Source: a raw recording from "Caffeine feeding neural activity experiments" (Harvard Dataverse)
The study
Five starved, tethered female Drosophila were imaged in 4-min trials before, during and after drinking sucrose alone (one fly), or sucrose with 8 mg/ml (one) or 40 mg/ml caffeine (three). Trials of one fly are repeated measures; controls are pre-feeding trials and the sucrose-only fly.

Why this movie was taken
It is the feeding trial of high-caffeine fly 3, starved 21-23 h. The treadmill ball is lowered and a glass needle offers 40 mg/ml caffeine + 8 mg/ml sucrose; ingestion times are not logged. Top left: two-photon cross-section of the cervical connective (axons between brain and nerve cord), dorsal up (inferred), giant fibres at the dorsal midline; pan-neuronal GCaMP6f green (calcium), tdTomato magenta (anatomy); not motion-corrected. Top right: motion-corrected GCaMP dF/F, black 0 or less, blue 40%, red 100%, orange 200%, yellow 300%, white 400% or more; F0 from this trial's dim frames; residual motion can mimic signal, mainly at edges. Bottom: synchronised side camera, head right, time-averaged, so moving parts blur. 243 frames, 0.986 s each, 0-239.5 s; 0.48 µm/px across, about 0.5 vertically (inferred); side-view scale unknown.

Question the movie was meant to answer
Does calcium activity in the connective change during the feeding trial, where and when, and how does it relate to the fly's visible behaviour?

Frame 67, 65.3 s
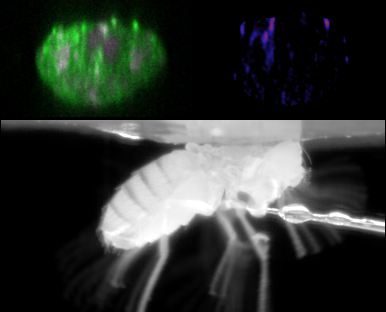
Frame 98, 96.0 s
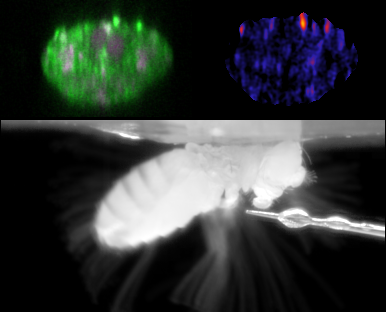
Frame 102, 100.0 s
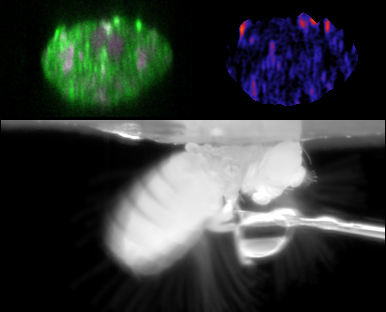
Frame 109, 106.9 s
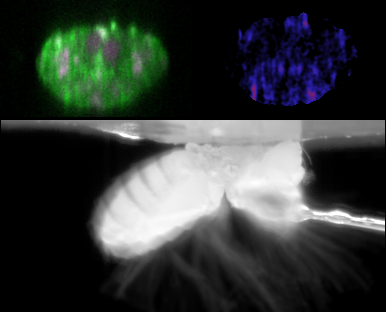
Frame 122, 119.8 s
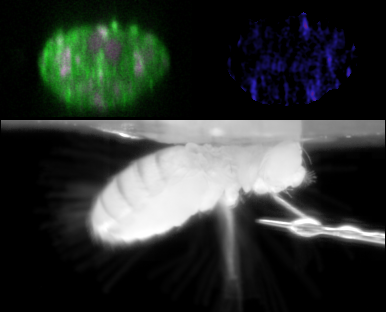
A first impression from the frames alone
Dorsal-edge axons burst with the labellum out but unfed, and are quiet when fluid meets the mouth. Seen: the dorsal-edge groups burst at 67-71 s with the labellum projecting, are quiet while the proboscis dips into the drop at 91-93 s, burst again at 94 s as it leaves, and vanish within one frame at 100.9 s when fluid bridges to the mouthparts. Raw GCaMP follows, with much smaller tdTomato changes in the 67-71 s burst. Inference: they may signal extension or food search without consumption, and be suppressed by fluid contact or ingestion. They also burst at 4-5 s and 9.9 s with no labellum extension noted, and the same fly's unfed trial contains them, so food is not required. Ascending neurons tied to proboscis extension are known; a gate between extension and ingestion would be the new part.

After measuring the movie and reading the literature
Top-edge nerve bursts do not track mouth extension
In one fly, paired nerve fibres along the top edge of the neck cord flare briefly, but only 2 of 7 flares came with the mouthparts out, and none of 21 mouthpart extensions without food produced one, so they are unlikely to signal reaching for food.

What counts against my reading comes first: within the feeding trial, labellum-out frames do have higher activity (circular p=0.004) and drop-contact frames lower (p=0.027). Ingestion was not logged and pumping is not resolved, so a true contact-triggered test cannot be run.

The bursts are real. At frames 69-73 the paired edge groups reach 58-140% dF/F, fall to 0-7% at 90-95 and fire again at 96. After realignment, edge GCaMP roughly doubles while edge tdTomato rises at most 1.18-fold and the core stays flat; the near-midline group around frames 96-102 is partly movement.

The proposed timing is weaker than stated. Two of four bursts coincide with a visible labellum, and two of four labellum-out episodes contain a burst. At frames 68-70 the labellum is meeting the needle, so 'unfed' is insecure. The loss at frame 103 follows an earlier decline. All five drop contacts are quiet at the edges, but only one had preceding activity to suppress, and the near-midline group stays active, up to 46%, in contact.

The decisive test is the same fly's unfed trial. An extension signal without consumption should fire there. None of 21 extension episodes contains a burst; their 51 frames average 6.3% against 15.1% elsewhere (p=0.004), and 5.0% against 15.9% when matched for stillness (p=0.007). Raw GCaMP/tdTomato agrees. The same regions detect three strong bursts in that trial, none with extension. Over both trials, two of seven bursts overlap extension. The reader's refuting condition, bursts unrelated to extension once stillness is matched, is met for unfed extension.

What the axons report is untested. Raised forelegs accompany three of three unfed bursts (p=0.025) and frames 5-6 and 96, but the feeding-trial test is not significant (p=0.12) and the largest burst occurs with still, hanging forelegs. Touch or arousal remains open.

Fly 1, with unmatched axons, is mixed: one midline spot is high at three of six dry extensions, all before the first drop, yet it rises before the labellum appears once and fires during two of four contacts. Fly 2 has no equivalent. The claim therefore covers one fly.

One-second averaging prevents ordering events within a frame; it would not by itself make bilateral bursts. The nearest opened paper, Chen et al. 2023, reports proboscis-extension ascending neurons that rise over extension trains, the opposite of the unfed pattern here. The source paper's passages describe walking activity and late caffeine waves, not these bursts. A gate restricted to food contact is not excluded, but has two bursts behind it.

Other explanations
(1) Extension signal suppressed by fluid contact, as proposed (about 5%). For: 2 of 4 bursts, 5 of 5 quiet contact episodes, within-trial p=0.004. Against: 0 of 21 unfed extensions, 5 of 7 bursts without extension, quiet labellum-out episodes 78-83 and 145-146.
(2) Food-context-only extension signal or fluid suppression (about 10%). For: the within-trial association. Against: 2 of 4 labellum-out episodes without a burst, 2 of 4 bursts without labellum, only 1 of 5 contacts with preceding activity.
(3) Foreleg lifting or head grooming as a partial account (about 30%). For: foreleg-in-front proxy >=0.88 percentile at 3 of 3 unfed bursts (top-20% frames, circular p=0.025), 0.94 and 0.93 at frames 5-6 and 96. Against: feeding-trial test not significant (p=0.12); frame 11 (0.28); the largest burst, 69-72, has hanging still forelegs (its 0.86 comes only from frame 74, as the burst ends).
(4) Arousal or touch/tug at mouth or legs (about 35%). For: needle or drop events near 69-71 and 96. Against: unfed bursts have no needle; no touch log, so untested.
(5) Stillness (about 5%). Against: most of the stillest 15% of frames are quiet; frame 96 moves.
(6) Motion/edge artefact for the main bursts (about 10%). For: edge ROIs, drift, midline tdTomato up to 1.36x at 96-102. Against: edge tdTomato <=1.18x with about twofold GCaMP, core flat.
Rivals overlap and do not sum to 100%.

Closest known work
Nearest, PMC10076225 (Chen et al. 2023, passages opened): connective axons of genetically identified ascending neurons encode rest, walking, foreleg behaviours, eye grooming and proboscis extension; PE-ANs (SS31232) ramp over trains of spontaneous extensions. Same: connective axons with GCaMP and tdTomato alongside behaviour. Differs: these axons are unidentified and are lower, not higher, in unfed extension frames. Left as new: only an unexplained dorsal-edge burst in one fly.
PMC9411199 (Hermans et al. 2022, passages opened): same data and preparation; slow whole-connective waves, not seconds-long edge bursts.
PMC6197219 (2018 VNC imaging; abstract only): VNC activity in grooming and walking; no feeding in the abstract.
PMC9292995 (abstract only): brain circuit from taste to proboscis motor neurons; not the connective.

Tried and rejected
Z-motion: rejected for the main edge bursts by realignment, not for the midline group at 96-102. Stillness: rejected. Extension as driver: rejected by the unfed trial, including sharpness-matched and start-trimmed versions. Foreleg lifting as sole cause: rejected (69-72, 11; p=0.12 in the feeding trial).
Fly 1 feeding, unmatched axons: MidA was high at 3 of 6 scored dry-extension episodes (8-9, 40, 45-46) and near zero at 3 (75-76, 171-180, 181); the three high ones precede the first drop contact, which resembles the claim. But MidA was already 334% at frame 7, before the labellum was seen, reached 89% in contact 60-74 and 79% in 160-166, though only 3 and 21% in contacts 82-86 and 92-157; Llat reached 152% in contact 60-74. It neither confirms nor refutes.
Averaging and display: each frame is a 0.986 s average of 16 scans, so order within a second, including 'within one frame', cannot be resolved; dF/F is clipped at 0 and F0 is set per trial, so ROI means cannot show dips and levels across trials are not strictly comparable. Averaging could not itself create the bilateral bursts, but a single optical plane and edge ROIs leave small z-shifts possible. Hand scoring by one unblinded reader; ROI means include unresponsive pixels; naive Spearman p values ignored.

